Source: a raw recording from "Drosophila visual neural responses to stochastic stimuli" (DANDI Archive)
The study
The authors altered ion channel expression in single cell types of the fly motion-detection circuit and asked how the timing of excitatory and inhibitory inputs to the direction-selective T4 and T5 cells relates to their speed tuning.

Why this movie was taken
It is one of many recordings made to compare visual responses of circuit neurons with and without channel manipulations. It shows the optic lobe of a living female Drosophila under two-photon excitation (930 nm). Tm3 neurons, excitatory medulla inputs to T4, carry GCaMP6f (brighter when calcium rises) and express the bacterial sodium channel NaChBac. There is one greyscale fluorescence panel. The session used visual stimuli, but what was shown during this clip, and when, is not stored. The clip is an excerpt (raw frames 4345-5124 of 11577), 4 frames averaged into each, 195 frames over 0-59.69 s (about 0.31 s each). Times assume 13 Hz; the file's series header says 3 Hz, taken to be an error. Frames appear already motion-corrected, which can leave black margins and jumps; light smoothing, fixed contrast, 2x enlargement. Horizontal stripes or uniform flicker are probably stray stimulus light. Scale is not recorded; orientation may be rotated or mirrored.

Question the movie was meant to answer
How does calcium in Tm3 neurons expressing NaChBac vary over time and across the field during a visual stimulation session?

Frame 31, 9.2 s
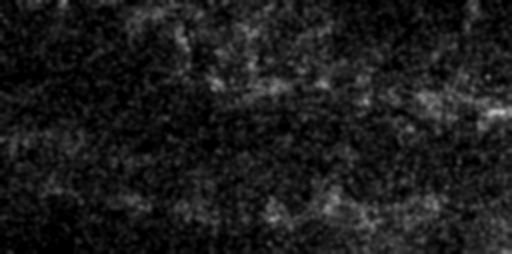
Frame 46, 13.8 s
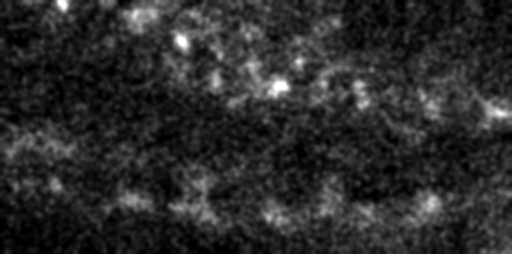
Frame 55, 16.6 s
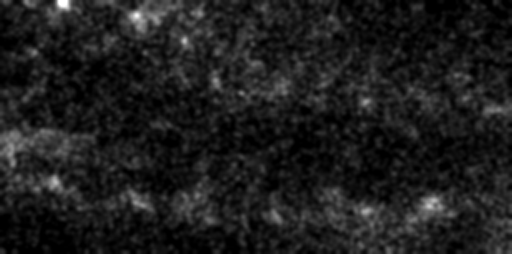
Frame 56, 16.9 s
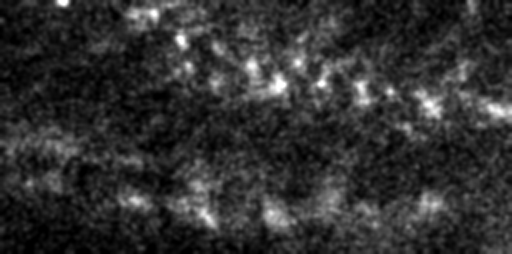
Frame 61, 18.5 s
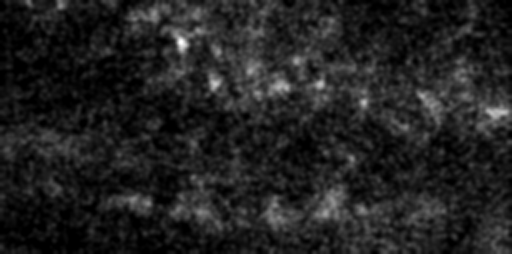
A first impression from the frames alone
Tm3 cells fire at the end of the stimulus period, often straight out of a calcium trough. Frames: six times (about 7.7, 17, 27, 37.5, 47 and 57 s) central sites peak just as near-end sites fall. Several of these peaks come directly from a dim state: 16.6 to 16.9, 26.2 to 26.5, 36.6 to 37.2, 46.8 to 47.1 and 56.6 to 57.2 s. Peak size varies from cycle to cycle, while near-end periods look more alike. Established: Tm3 is mainly an ON cell; NaChBac inactivates slowly, and hyperpolarization relieves inactivation of voltage-gated sodium channels. Inference: the simplest cause is a return from a dark last stimulus value to an intermediate level, which is a light increment. Alternatives are release of surround inhibition, or a post-inhibitory rebound in which the preceding hyperpolarization makes more NaChBac available. The last would be a new way for the manipulation to reshape T4 input. Rebound is not shown, and the peaks at 7.7 and 27 s are only moderate.

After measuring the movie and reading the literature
Central Tm3 columns brighten at stimulus end, one fly
In one fly, a central group of light-responsive neurons brightened at what looks like the end of a repeating 5-second visual stimulus in five of six cycles, just as neighbours dimmed; three other flies with readable responses did not do this, and a return from dark to grey light is the likeliest but untested cause.

The tests that matter most could not be run: the stimulus is not stored, voltage was not recorded, and the full session is not available. Whether the near-end fall is stimulus offset, and what drives the central response, are therefore inferred.

Tm3 neurons carry light-increment signals to the motion detector T4. In this NaChBac fly, near-end columns brighten for about 5 s and dim for about 5 s on a 10.0 s clock. Central columns, in both layers, brighten together as the near-end columns start to fall. The central average peaks near all six falls, but steps upward in five of six; in the fourth cycle a larger response had just ended. Ten of eleven central and far-end sites step up in at least five cycles, and all four near-end sites step down in all six. The averaged central signal is highest at lag zero. Small shifts and opposite-sign changes in the same frames exclude motion and uniform stray light. Four-frame averaging blurs order by about 0.3 s, so it cannot tell offset from the last moments of the stimulus, and the 60 s excerpt may be an unusual run.

The 'trough' is resting level. Three of the five listed jumps start at baseline; the other two start above it. Offset events are also not unique: brief events occur within periods, and the largest in the clip is one of these. Calcium may miss hyperpolarization, so inhibition is neither shown nor excluded.

Three other flies have clear 10 s locking: one NaChBac, one control, one slo. None shows the offset rise, while the same measurement finds 46% of bright pixels in the main movie. Another NaChBac fly and the sloRNAi fly lock too weakly to test. My earlier comparison used projected offset times that were 1.5 s wrong for the control; the fitted version replaces it and gives the same answer for the testable flies. The response is thus one fly's, and one of two testable NaChBac flies'; a genotype effect cannot be judged on that.

A light increment from a darker end state to an intermediate level is the best account, at about even odds. Its weakness is the regularity here and the absence elsewhere. Release of surround inhibition also fits the swap between neighbours. Rebound through NaChBac is a known kind of event in Kenyon cells (PMC12487611), but here it lacks any sign of hyperpolarization, any dependence of peak on trough (n = 6), and repetition in the other testable NaChBac fly. The source paper could not be opened. The stimulus trace would settle most of this; rebound needs voltage recording during dark steps.

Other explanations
Release of surround or sustained inhibition at offset, about 27%. For: central columns are low in most raised periods while near-end ones are high, and they swap at the fall in 5 of 6 cycles. Against: the low state is only resting level, which calcium may not resolve below; cycle 4 had strong central activity during the period; no swap in 3 testable flies.
Late ON events inside the stimulus, ending near its end, about 14%. For: the central rise leads the near-end fall by 0-0.5 s and cycle 3 is early; 6 cycles only. Against: highest average exactly at lag 0; GCaMP decay alone would delay the near-end fall.
NaChBac post-inhibitory rebound, about 6%. For: NaChBac potentials can follow hyperpolarizing steps in Kenyon cells; events are broad. Against: no hyperpolarization seen; absent in the one other testable NaChBac fly; largest event follows no trough; trough depth does not predict peak (rho = -0.37, p = 0.47, n = 6).
Stray light, motion or processing, about 3%. The clip averages 4 frames and was motion-corrected; averaging can blur onset order by about 0.3 s and so could hide which comes first, but cannot make opposite changes in different columns. The 60 s excerpt (6 cycles) could have selected an unusual run.

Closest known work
Nearest opened: PMC12487611 (passages). Patch recordings of NaChBac-expressing Drosophila Kenyon cells; slow NaChBac potentials could occur with a depolarizing step and/or at the end of a hyperpolarizing step, not in controls. Same: channel, and response after hyperpolarization. Differs: voltage in olfactory cells with injected current. New here would be only the same in Tm3 under visual stimulation, which this movie does not show.
PMC13211874 (passages): Mi1 calcium responds to light onset and returns to baseline at offset, with fast ON and slow OFF subfields. Differs: no Tm3 offset peak in the passages read, no NaChBac.
PMC8371135 (passages): contrast-opponent centre-surround responses in OFF-pathway cells, with Mi1 and Tm3 as central T4 inputs. Differs: no Tm3 recording at stimulus end in the passages read.

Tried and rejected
Drift (shifts at most 2 px). Uniform stray light. Chance placement of windows in raised periods (0 of 5,000). A below-rest trough (not found). Trough depth predicting peak (rho = -0.37, p = 0.47; rise against trough, rho = -0.77, p = 0.07, is circular). A travelling wave (events synchronous). My own projection of offset times by raw frame number (1.5 s off in the control), replaced by a fitted phase. Fitting phase to the mean of all bright pixels (moved to 8.0 s in the main movie by the offset events themselves), replaced by the best-locked pixels, which recover the positive control.

